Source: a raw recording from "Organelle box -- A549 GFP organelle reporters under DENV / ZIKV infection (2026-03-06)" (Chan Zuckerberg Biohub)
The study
Live A549 human lung adenocarcinoma cells, each well carrying one GFP-tagged organelle marker, were filmed every 6 h on a spinning-disk confocal in two uninfected wells, one dengue-infected well and one Zika-infected well. The collection allows organelles and cell shape to be compared across these conditions.

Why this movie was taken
It is one of 9 dengue fields (well C6) with the PEX3 marker; nobody chose it for what it shows. Left panel: GFP-tagged PEX3, marking peroxisomes, as the archive's maximum projection, which may not span the whole cell depth; gamma 0.7, fixed contrast, brightest parts can saturate. Right panel: label-free phase of the same field, one plane, reconstructed from brightfield. 0.353 µm per pixel. Four frames, at 0, 6, 12 and 18 h after the first; filming began a few hours after virus was added, exact delay and dose not given. No channel reports which cells are infected. Cells can move, divide or detach unseen between frames. No correction for bleaching, drift or focus. Fields of one well may overlap and are not independent replicates.

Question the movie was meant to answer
In a well given dengue virus, do the number, brightness or distribution of peroxisomes, or the shape, number and position of the cells, change over 18 h, and does any change differ from that in uninfected wells?

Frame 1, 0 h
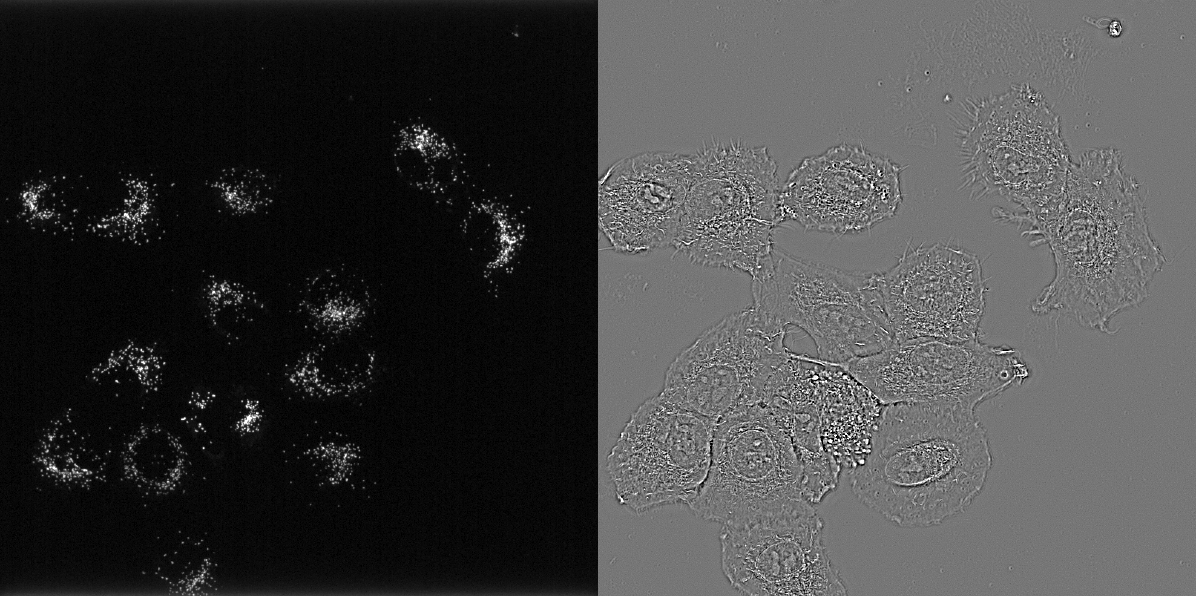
These A549 lung epithelial cells carry GFP-tagged PEX3, a peroxisomal membrane protein that docks PEX19 so that other membrane proteins can be inserted. Peroxisomes oxidise very-long-chain fatty acids, begin ether-lipid synthesis, handle hydrogen peroxide and host some of the antiviral adaptor MAVS. Dengue replicates on remodelled ER membranes, and in other work flavivirus capsid bound PEX19 and peroxisomes were lost. The experiment therefore probes whether peroxisome number or placement changes in this dengue-exposed well, with uninfected wells needed for comparison.

At this point, a few hours after virus addition, the peroxisome population looks intact. Each of roughly fifteen cells holds many separate puncta and little diffuse signal, so PEX3 is being targeted to discrete organelles. In most cells they gather in a crescent on one side of the nucleus, probably because microtubule motors hold them near the centrosome; in one lower cell they ring the nucleus.

Most cells are flat and well spread, in contact with neighbours or edged with fine protrusions or retraction fibres. One compact, coarsely granular cell in the lower cluster packs its peroxisomes tightly, and its narrow neighbour has only a sparse set. That granular cell may be stressed, but nothing here shows whether it, or any other cell, is infected.

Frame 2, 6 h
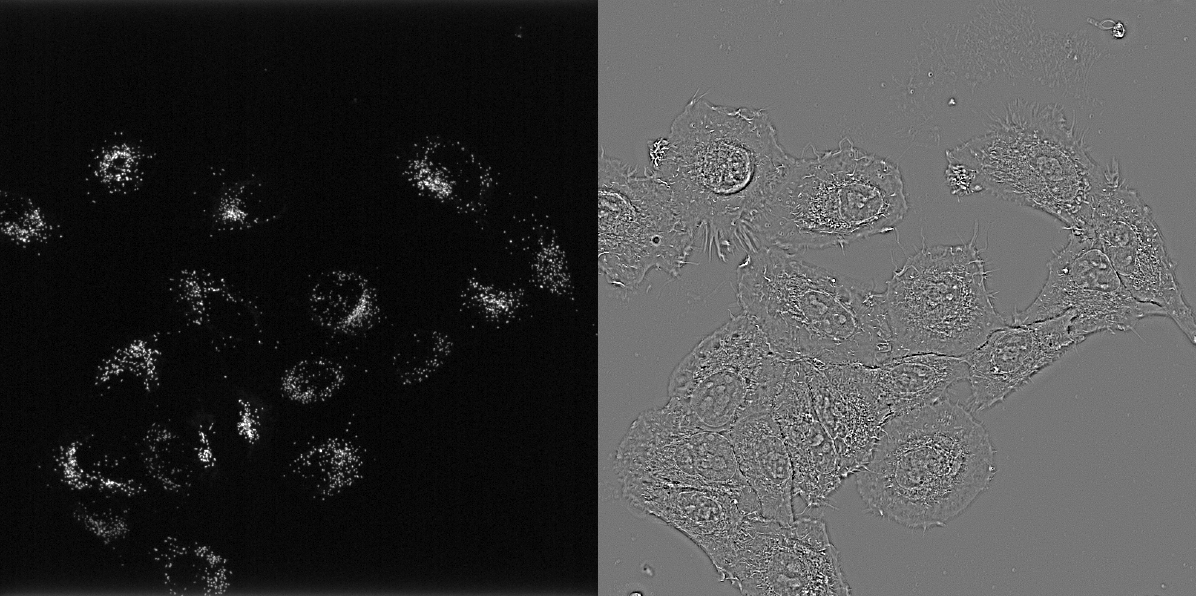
The culture is growing while keeping its peroxisomes. About fifteen cells have become roughly eighteen, most simply by division between frames, although no mitosis was caught and a cell could have moved in. The clearest candidates are the cell at the right edge and the elongated one on the right of the lower cluster: each spot now holds two smaller, adjoining cells whose PEX3 signals add up to about that of the cell before. The right-edge pair share it almost evenly, but the other pair split it about three to one, so one daughter keeps most of the peroxisomes and the other begins with a thin set. In HEK293 and HeLa cells peroxisomes gather at the spindle poles and are shared equally (PMC2633614), so this looks like a less orderly partition. The thin set need not mean viral loss. The lower cell whose peroxisomes formed a ring may be the third to divide, since two dim sets now lie in and beside its place, but the lower of these could instead be an arrival.

PEX3 remains on discrete puncta. Several cells have reorganised them: in the upper-left cell a crescent has become a compact ring over a rounded central body, cause unclear.

The coarsely granular cell has probably flattened into its neighbours, its peroxisomes still tightly packed, which weakens my suggestion that it was stressed. No widespread cytopathic effect is visible.

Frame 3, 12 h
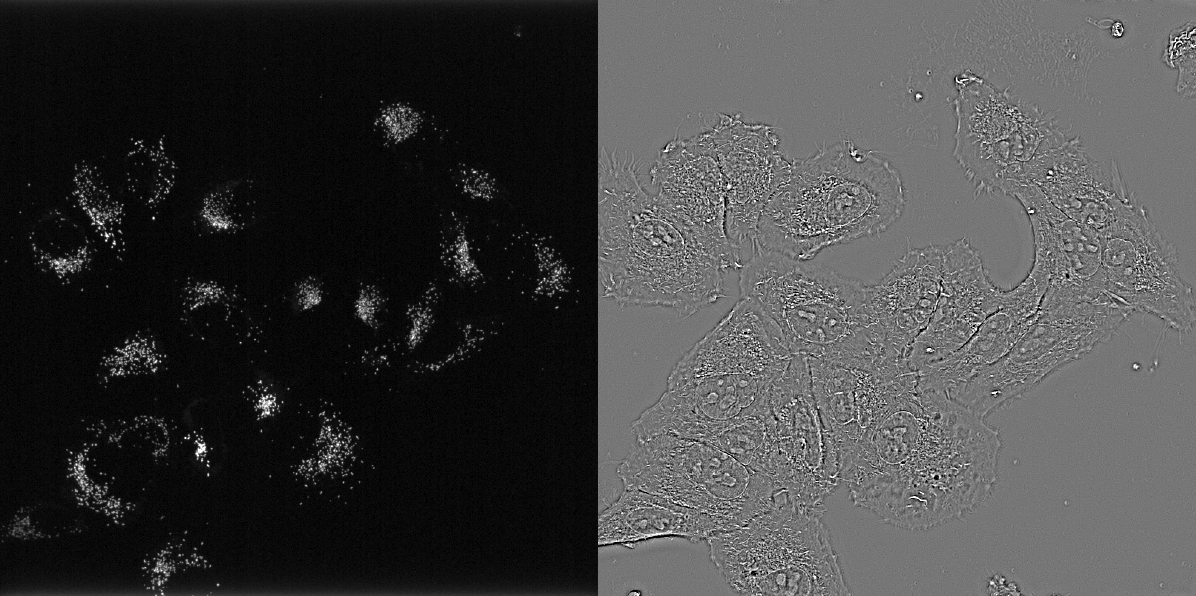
The culture keeps proliferating and its peroxisomes are passed on. The total rises from about eighteen to about twenty-one cells, best explained by three divisions between frames: the upper-left cell, the upper-right cell and the central one are each replaced by two smaller neighbours with separate peroxisome sets, the upper-left and central pairs meeting along a fresh boundary. The rounded body ringed by peroxisomes at 6 h, whose cause I called unclear, was therefore probably a cell approaching mitosis.

The central daughters hold similar, compact clusters, but both the upper-left and the upper-right pairs are unequal, with about 2.5 times as much PEX3 signal in one cell as in its neighbour. In the central and upper-right pairs the two signals add up to about that of the cell before, as expected if daughters divide an existing stock; where peroxisomes lie at cytokinesis probably sets each share. In the broad lower-right cell, undivided, the nucleus has shifted roughly 14 µm to one side while the peroxisomes stayed where they were, leaving them as a broad crescent beside it. Their spread has not narrowed, and two small round bodies about 2 µm wide now lie among or near them.

PEX3 stays punctate, and the faint lower-left cell was already faint at 6 h. There is no general peroxisome loss or cell death; infection may be sparse, early or mild here.

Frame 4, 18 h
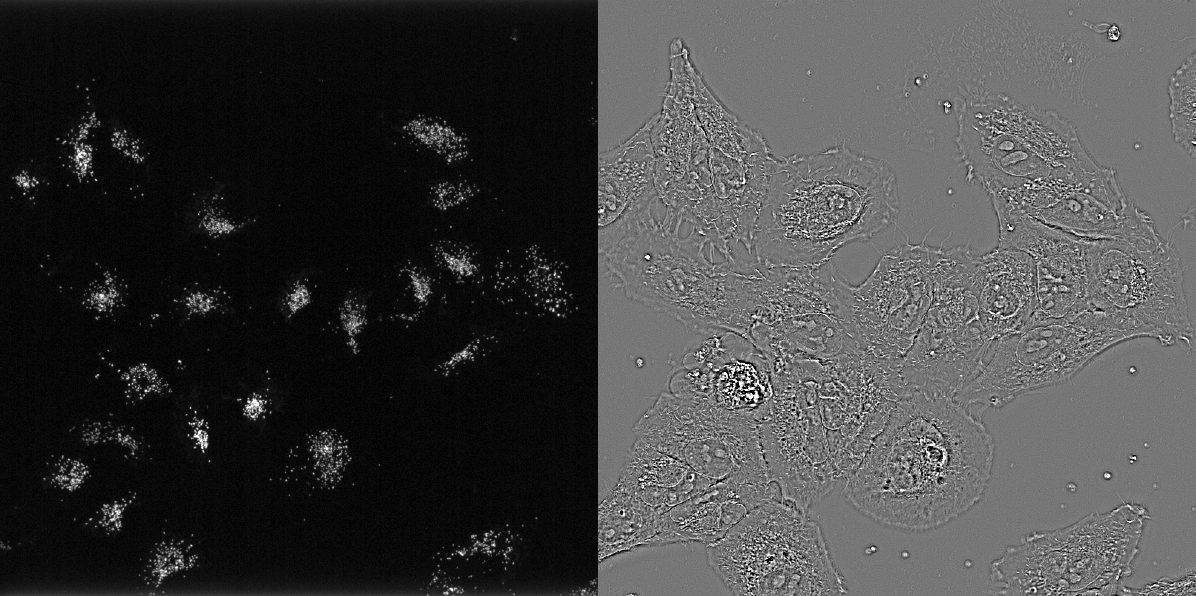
One cell in this well is now in trouble while its neighbours carry on. The flat cell left of centre has contracted into a coarsely granular body about 19 µm across with bleb-like lobes, probably the early stage of apoptosis. Mitotic rounding is less likely given this coarse, lobed surface. Its peroxisomes remain discrete puncta, now in a ring around a dark centre. About two-thirds of its PEX3 signal remains, and the drop may only reflect a taller cell that the projection does not span. Dengue, handling stress or ordinary turnover could each be the cause.

The broad lower-right cell has regained the nearly circular outline it had at 6 h, so that shape is not new. What is new is a group of conspicuous vacuole-like bodies beside its nucleus, the largest some 8 µm across, where two small ones lay at 12 h. Its peroxisome crescent has gathered into a cluster over and around them. Across the field the peroxisome sets tighten: the typical distance of a punctum from the centre of its set falls from about 6.7 to 5.5 µm. The upper-left daughters, elongated to a shared tip, keep their nearly threefold difference in PEX3 signal.

The lower-left crescent cell has probably divided, into two cells with almost equal PEX3 signals that add up to its own. Other cells have entered at the lower right and probably at the left edge, so the higher count is not division alone. No general peroxisome loss appears over 18 h; whether the tightening is viral needs the uninfected wells.

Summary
These A549 cells import PEX3 into peroxisomal membranes. They position the organelles, probably on microtubules, and share them out when they divide. At 0 h, about fifteen flat cells hold separate puncta, mostly in a crescent beside the nucleus. By 6 h there are about eighteen, including small adjoining pairs that fit divisions between frames, with PEX3 signals that add up to about that of the cell they replaced. By 12 h there are about twenty-one. The upper-left cell, whose peroxisomes ringed a rounded body at 6 h, has become two, so that ring probably preceded mitosis.

By 18 h about 23 full peroxisome sets are visible, plus slivers of cells at the edges; part of the gain is arrivals. The sets are more compact, though the cell at the far right keeps a broad scatter. One cell left of centre has contracted and blebbed, probably in early apoptosis, with its puncta largely retained. The broad lower-right cell, already nearly circular at 6 h, has gained conspicuous vacuole-like bodies. Most cells remain spread and in contact.

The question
Cell number rises across all four frames, and one cell changes shape strongly at 18 h. Peroxisomes stay punctate, with no general loss: resolvable puncta went from about 1,200 to 1,340 and total PEX3 signal rose about 20%. Because cells increased faster, puncta per set fell from about 80 to 57, which division, arrivals and overlap in tighter clusters could explain without virus. The sets do tighten: the typical distance of a punctum from the centre of its set fell from about 7.5 to 5.5 µm, most between 12 and 18 h.

Compared with four fields from the two uninfected wells, growth and some tightening are not special to dengue. By an automatic measure, the spread fell from 7.6 to 5.7 µm here and from 7.7 to 5.8 µm in a second dengue field, and from 7.2-9.0 to 6.4-7.3 µm in the uninfected fields. The dengue fields thus start alike and end tighter. This is a lead, not proof: both dengue fields come from one well, the uninfected fields are more crowded, so neighbouring sets may merge and look broader, and no cell is known to be infected. Coarsely granular cells also occur without virus. Other work reports peroxisome loss in dengue infection (PMC8874546); no such general loss is seen here within 18 h.

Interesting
1. Sister cells may inherit peroxisomes unequally. Three probable pairs split their PEX3 signal about 2.5-3 to 1, while three others share it almost evenly. In the upper-left and upper-right pairs the gap persists from 12 to 18 h, so rebuilding may take longer than 6 h. HEK293 and HeLa cells gather peroxisomes at spindle poles and share them equally (PMC2633614). The parentage is probable; the inequality is fairly sure. Minute-scale filming with puncta counts per volume would test it.

2. Two neighbours in the lower cluster keep unusually tight peroxisome sets, about 4 µm in spread, from 0 to 18 h; one set was dim at 0 h and brightens about twofold. They could be related cells with a stable microtubule layout, or infected ones, though being tight from the start argues against a change during filming. I am fairly sure of the clustering, not of the cause. Tubulin and centrosome labels, nocodazole and a dengue NS3 stain would separate these.

3. The lower-right cell's vacuole-like bodies, two small ones at 12 h and larger ones at 18 h, appear as its peroxisomes gather around them. Swollen endolysosomes, macropinosomes, lipid droplets or virus-induced vacuoles are all possible. I am moderately sure they are intracellular and unsure what they are. LAMP1, dextran and lipid dyes, with viral staining and uninfected controls, would identify them.

